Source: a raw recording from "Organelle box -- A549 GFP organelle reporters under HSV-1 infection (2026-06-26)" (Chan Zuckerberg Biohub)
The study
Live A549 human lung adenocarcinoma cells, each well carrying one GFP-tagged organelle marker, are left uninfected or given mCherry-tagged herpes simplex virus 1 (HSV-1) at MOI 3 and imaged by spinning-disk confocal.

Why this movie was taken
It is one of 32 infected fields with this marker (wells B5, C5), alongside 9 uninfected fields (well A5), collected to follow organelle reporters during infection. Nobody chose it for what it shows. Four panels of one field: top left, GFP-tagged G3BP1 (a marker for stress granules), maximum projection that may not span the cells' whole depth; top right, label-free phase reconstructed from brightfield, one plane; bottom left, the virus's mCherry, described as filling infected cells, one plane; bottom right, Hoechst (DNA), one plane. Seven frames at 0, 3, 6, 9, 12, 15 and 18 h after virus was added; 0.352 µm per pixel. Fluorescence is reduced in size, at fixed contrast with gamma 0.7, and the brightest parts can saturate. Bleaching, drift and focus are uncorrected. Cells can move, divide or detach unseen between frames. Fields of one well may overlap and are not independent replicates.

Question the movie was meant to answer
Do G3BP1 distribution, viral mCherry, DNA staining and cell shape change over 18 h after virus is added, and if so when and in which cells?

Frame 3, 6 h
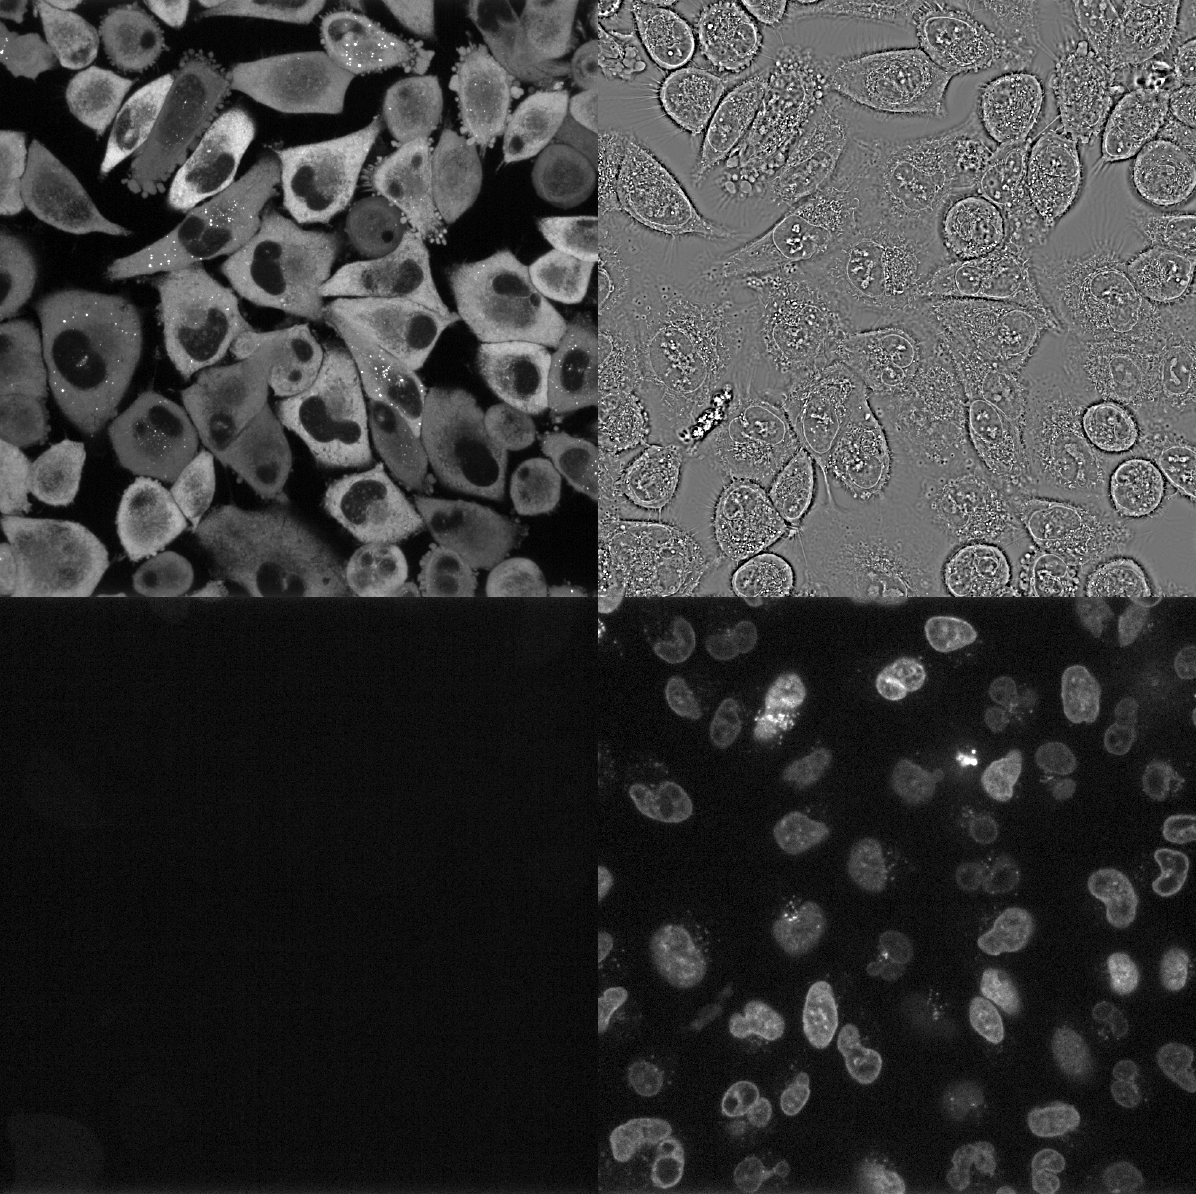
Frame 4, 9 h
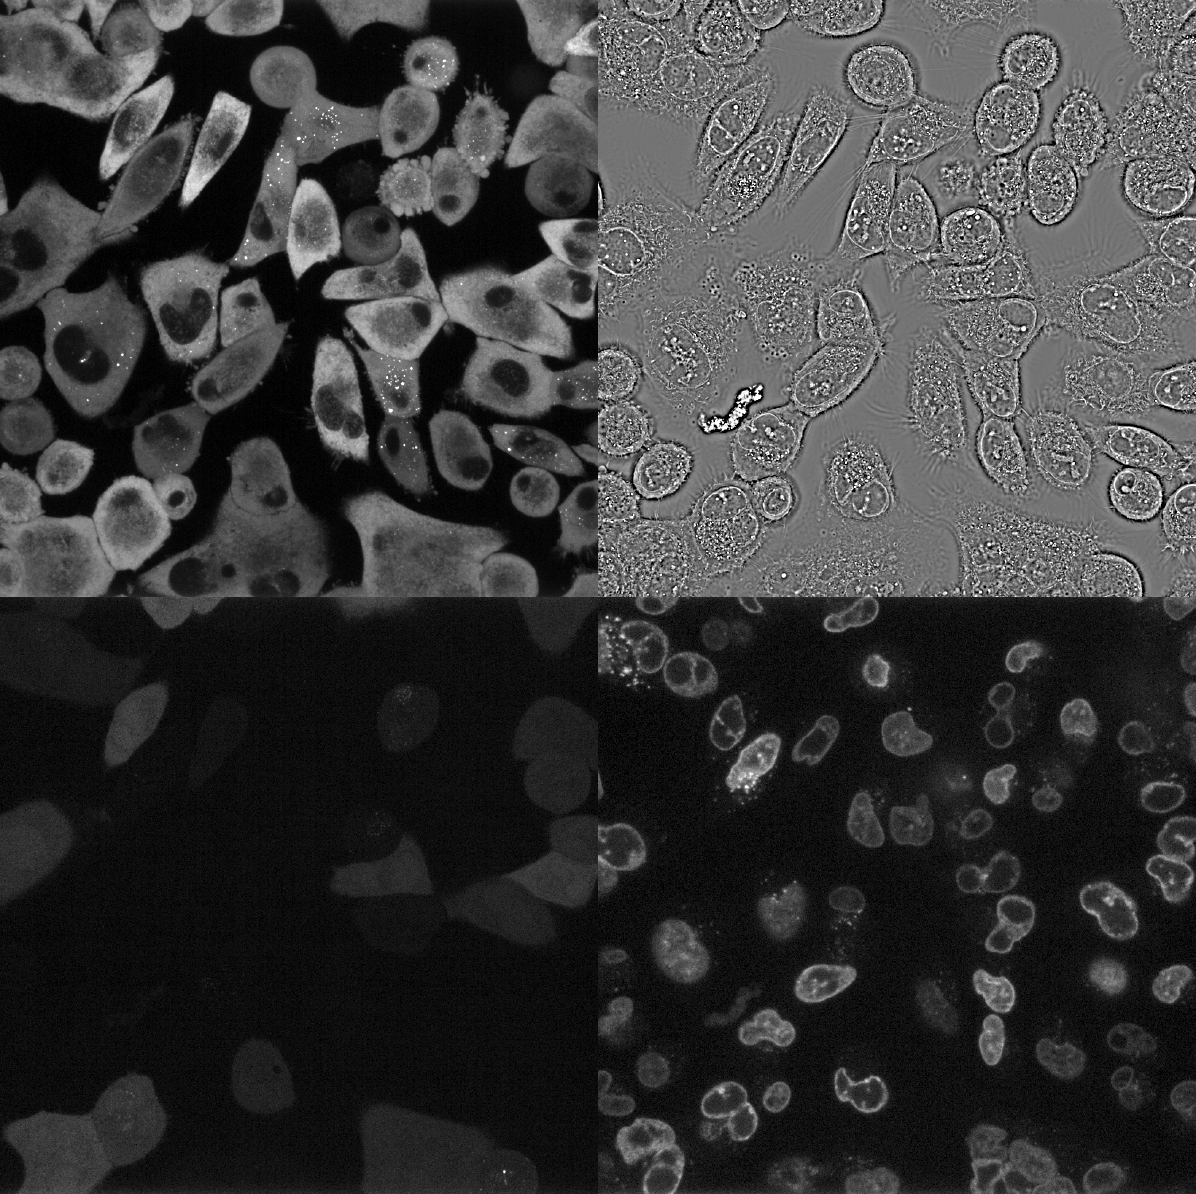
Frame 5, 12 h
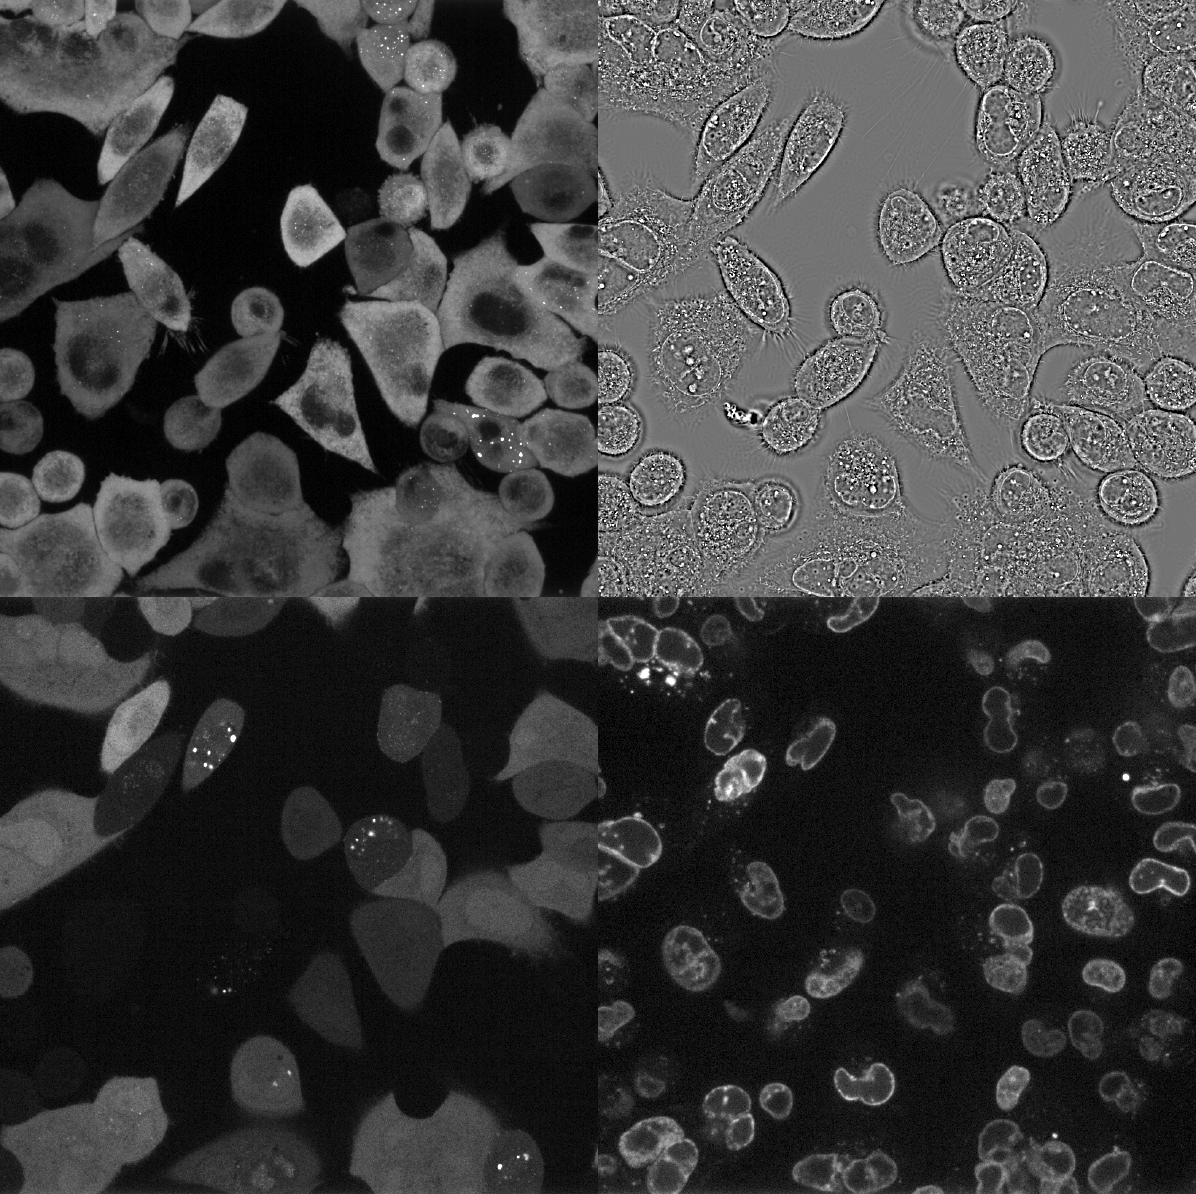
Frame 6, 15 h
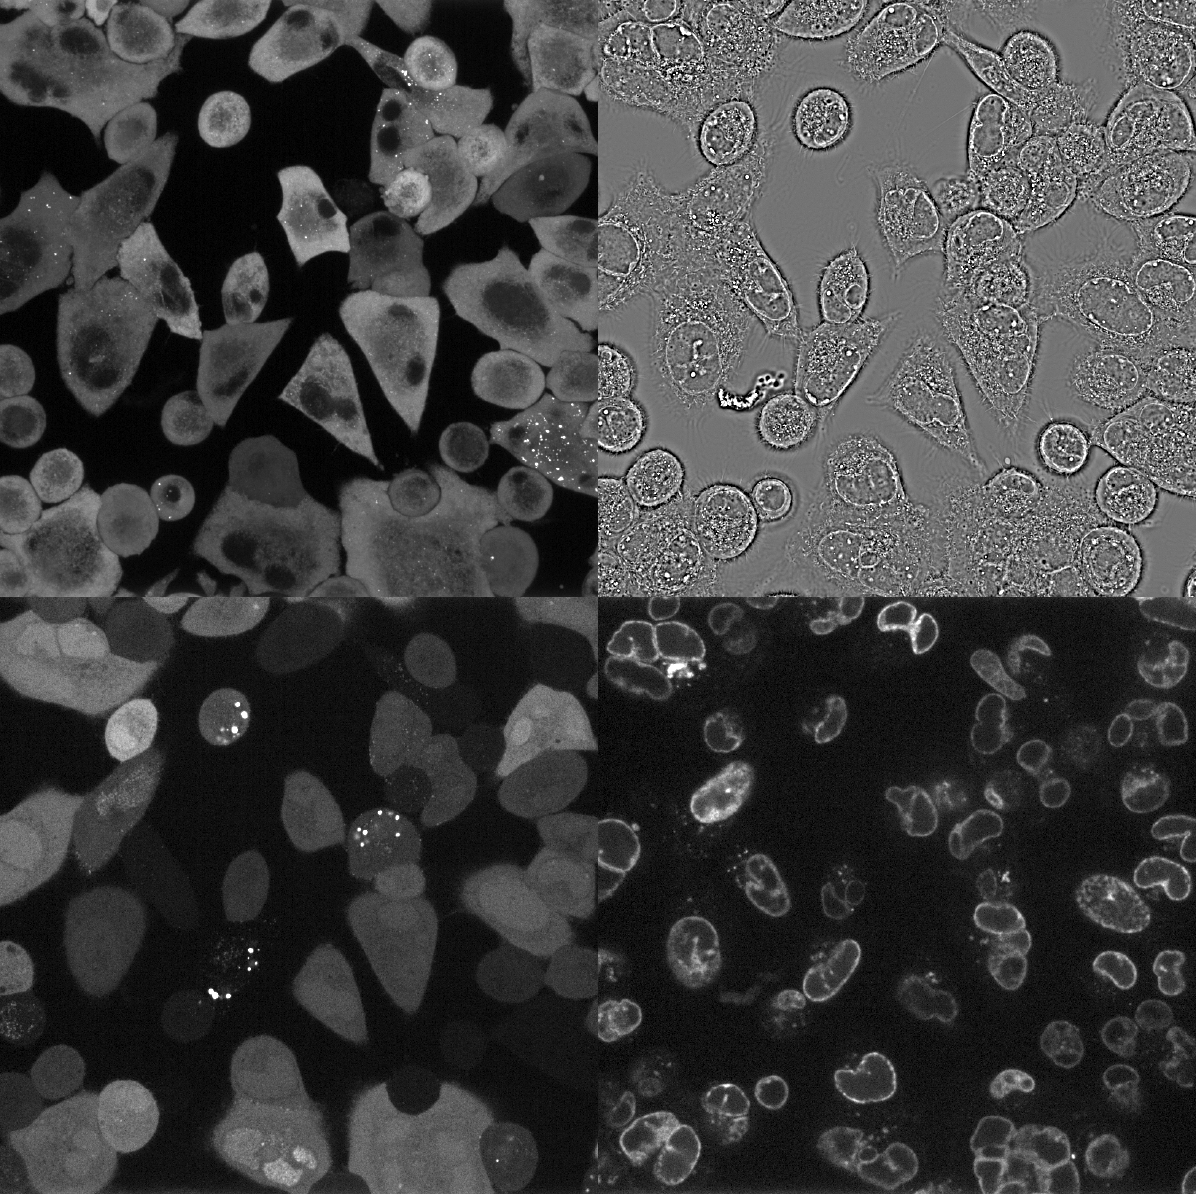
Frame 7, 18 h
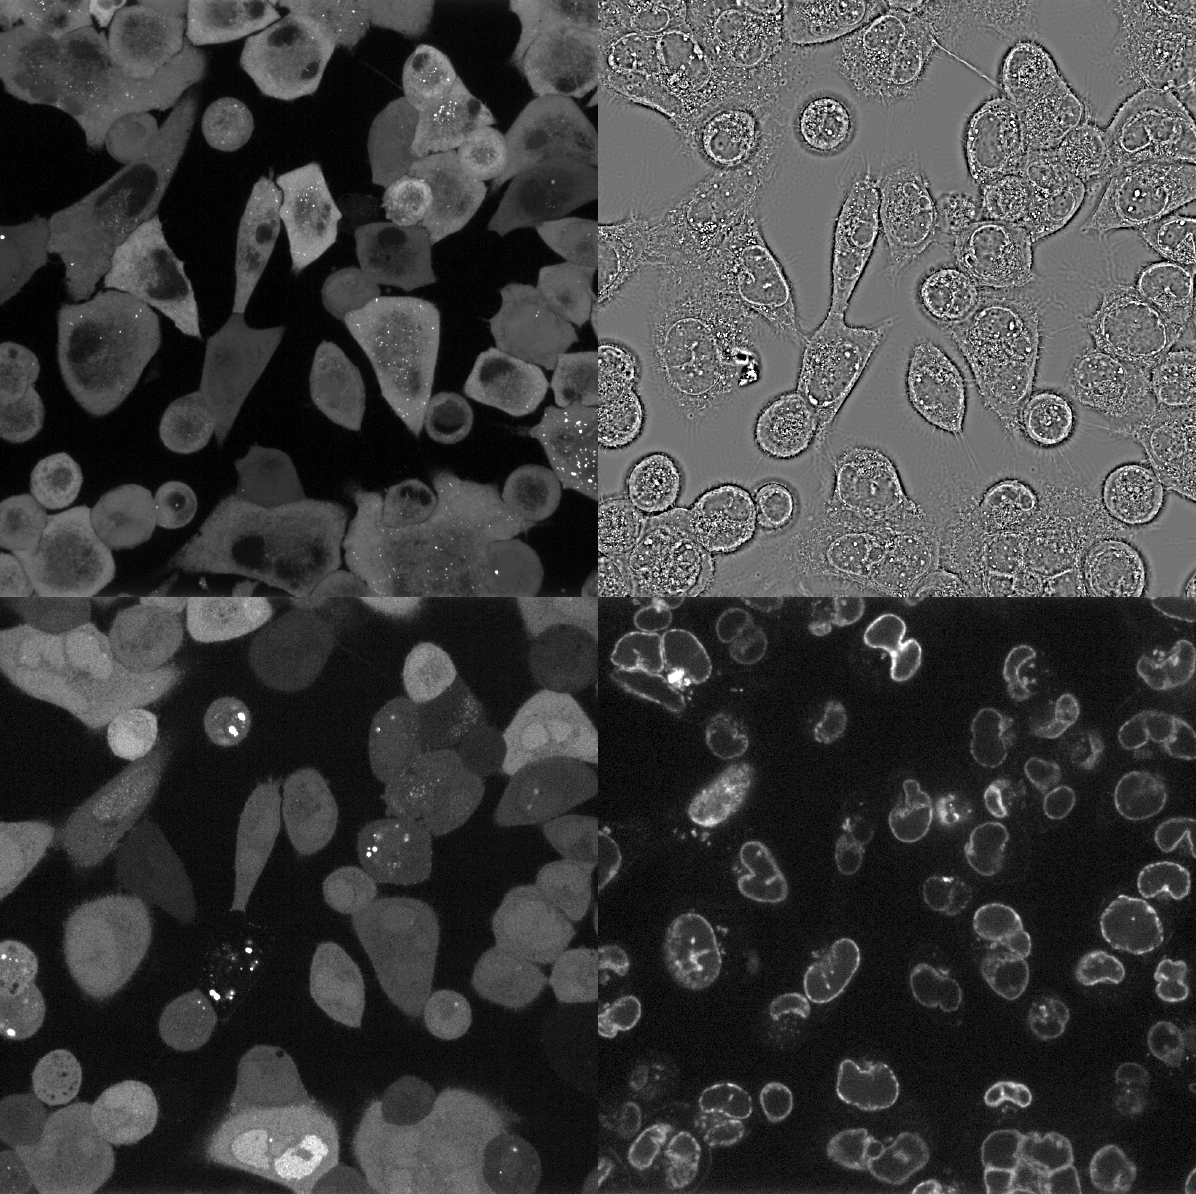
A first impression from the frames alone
Fine G3BP1 foci appear late, inside cells already expressing viral mCherry. Seen: the kite-shaped cell is mCherry-positive with diffuse G3BP1 at 15 h and holds many fine, scattered foci at 18 h (about 26 by the earlier count). The multinucleate lower-right cell gains similar foci. At 6-9 h it was mostly cells without clear mCherry that had foci, so the relation between foci and viral expression changes. Known: ICP34.5, Us11 and vhs oppose PKR/eIF2α-driven granules, and A549 cells can form small RNase L-dependent G3BP1 bodies. Inference: the late foci may be a different kind of body from the early coarse ones, made when late double-stranded RNA accumulates or viral control wanes. With 3 h sampling, it is unknown whether the foci last.

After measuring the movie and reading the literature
Late G3BP1 specks inside herpes-expressing cells
In four hand-picked lung cells that were already making a herpes virus reporter, tiny clusters of the stress-granule protein G3BP1 appeared or multiplied late in infection, but how common this is was not counted cell by cell.

What is missing comes first: no per-cell score of all virus-expressing cells was made, and nothing here identifies the bodies. The claim is limited to six cells chosen by eye, of which four gained G3BP1 foci after viral mCherry was visible.

The reader's two main examples hold. The kite-shaped cell has 2, 0 and 19 strict foci at 12, 15 and 18 h; the multinucleate cell has 0, 6 and 12. Pasting their own 18 h foci into earlier frames showed that about two thirds and over 80% would have been found. The compact cell is not clearly late, having faint specks by 9-12 h. One cell each in B_5_14 and C_5_10 behaves like the main examples; the followed cell in B_5_15 already had foci by 12 h and kept them to 18 h.

The population evidence is mixed. Strict counts rise steeply in mCherry-bright area, but sensitivity rises too. After correction, density about doubles from 12 to 18 h when pooled (6.1 to 11.5), rising in three of four fields and falling in C_5_10. Low-mCherry area has as many foci at 18 h, so late foci are not special to expressing cells. Uninfected fields have few strict foci, and larger ones, but sensitivity there is poor, so visual inspection of A_5_6 carries weight.

A different kind of late body is untested. Early and late foci share apparent size at the resolution limit; late ones are dimmer, partly as expected from detection bias.

The kite's history was missed. At 9 h its place is held by a foci-free, faintly mCherry-positive cell and a foci-bearing mCherry-negative cell; at 12 h by one body with three nuclear lobes, and area and G3BP1 signal near the sum. Fusion is likely but inferred. If so, the first foci largely disappeared on merging and the 18 h foci are a second episode: one event, no others searched.

The nearest paper opened, PMC13431489, already reports late G3BP1 granules in HSV-1-infected cells at 24-36 h; vhs-defective virus also gives late granules (PMC4810271). What remains new is the single-cell timing in A549 and the one merger. Projection could misassign foci at cell overlaps and hide some outside the stack, but is unlikely to create the kite's 18 h specks. The next test is a blind per-cell score and a search for mergers in all 32 fields, with short-interval imaging.

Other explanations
1) A distinct late body, e.g. RNase L bodies (~20%). For: late foci are dimmer (absolute contrast 149 vs 237, relative 0.87 vs 1.08, p=1.6e-6, foci pooled across fields). Against: same apparent area (p=0.99), but this is near the resolution limit, and early detection favours bright foci, so neither settles it.
2) Carry-over and threshold crossing: shown in B_5_15; explains an unknown share of the population rise, not the four followed cells.
3) Detection artefact from smoother cytoplasm: real and large for the strict count; excluded as sole cause only for the kite and multinucleate cells.
4) Foci of an overlapping cell assigned to the wrong cell because GFP is projected and mCherry is one plane: cannot be excluded at cell overlaps.
5) Bleed-through or debris: disfavoured.
6) General late stress: not seen in controls, within their limits.
7) Kite not a fusion; the lower cell left and the upper one spread: possible at 3 h sampling.

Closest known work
Nearest, opened: PMC13431489. GFP-G3BP1 HT1080 cells with HSV-1 at MOI 1 show more granule-bearing cells at 24 and 36 h, needing active virus. Same: late G3BP1 granules in HSV-1 infection. Left as new: A549, by 15-18 h, in individual cells with a viral reporter and a history.
PMC4810271 (opened), review: no SG accumulation with HSV-1 F and KOS; spontaneous late SGs with vhs-defective HSV-1. Same: late timing. Differs: strain and vhs status here are unstated.
PMC6821131 (opened): vhs and Us11 limit PKR activation, and vhs limits dsRNA; possible mechanism, no live foci in the passages read.
PMC7008361 (opened): RNase L bodies in A549 after poly(I:C), smaller and rounder than SGs; not HSV.
PMC8976915 (opened): G3BP1 granules in bystander cells in calicivirus infection; relevant to early mCherry-negative foci.
PMC6052315 (HSV-1 VHS and stress granules): not in the open collection, not read.

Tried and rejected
First blob detector responded to cell edges and did not separate controls. Strict ring detector: time-varying sensitivity. Absolute detector with spike-ins (an earlier slow run, a check, returned nothing): useful in mCherry-bright cells, dominated by texture in controls and low-mCherry cells, where its corrected values (23, 21, 26, 43 at 9-18 h) also rise and cannot be interpreted. Dropped on re-check: the claim that all four fields rise (C_5_10 does not after correction), and the claim that controls are cleanly empty.
Could processing produce it? Maximum projection can hide foci outside the stack or stack two cells, and downscaling limits size to a few pixels; gamma was inverted with an assumed black point. These affect counts and cell assignment; they are unlikely to create dozens of specks only at 18 h in the kite.

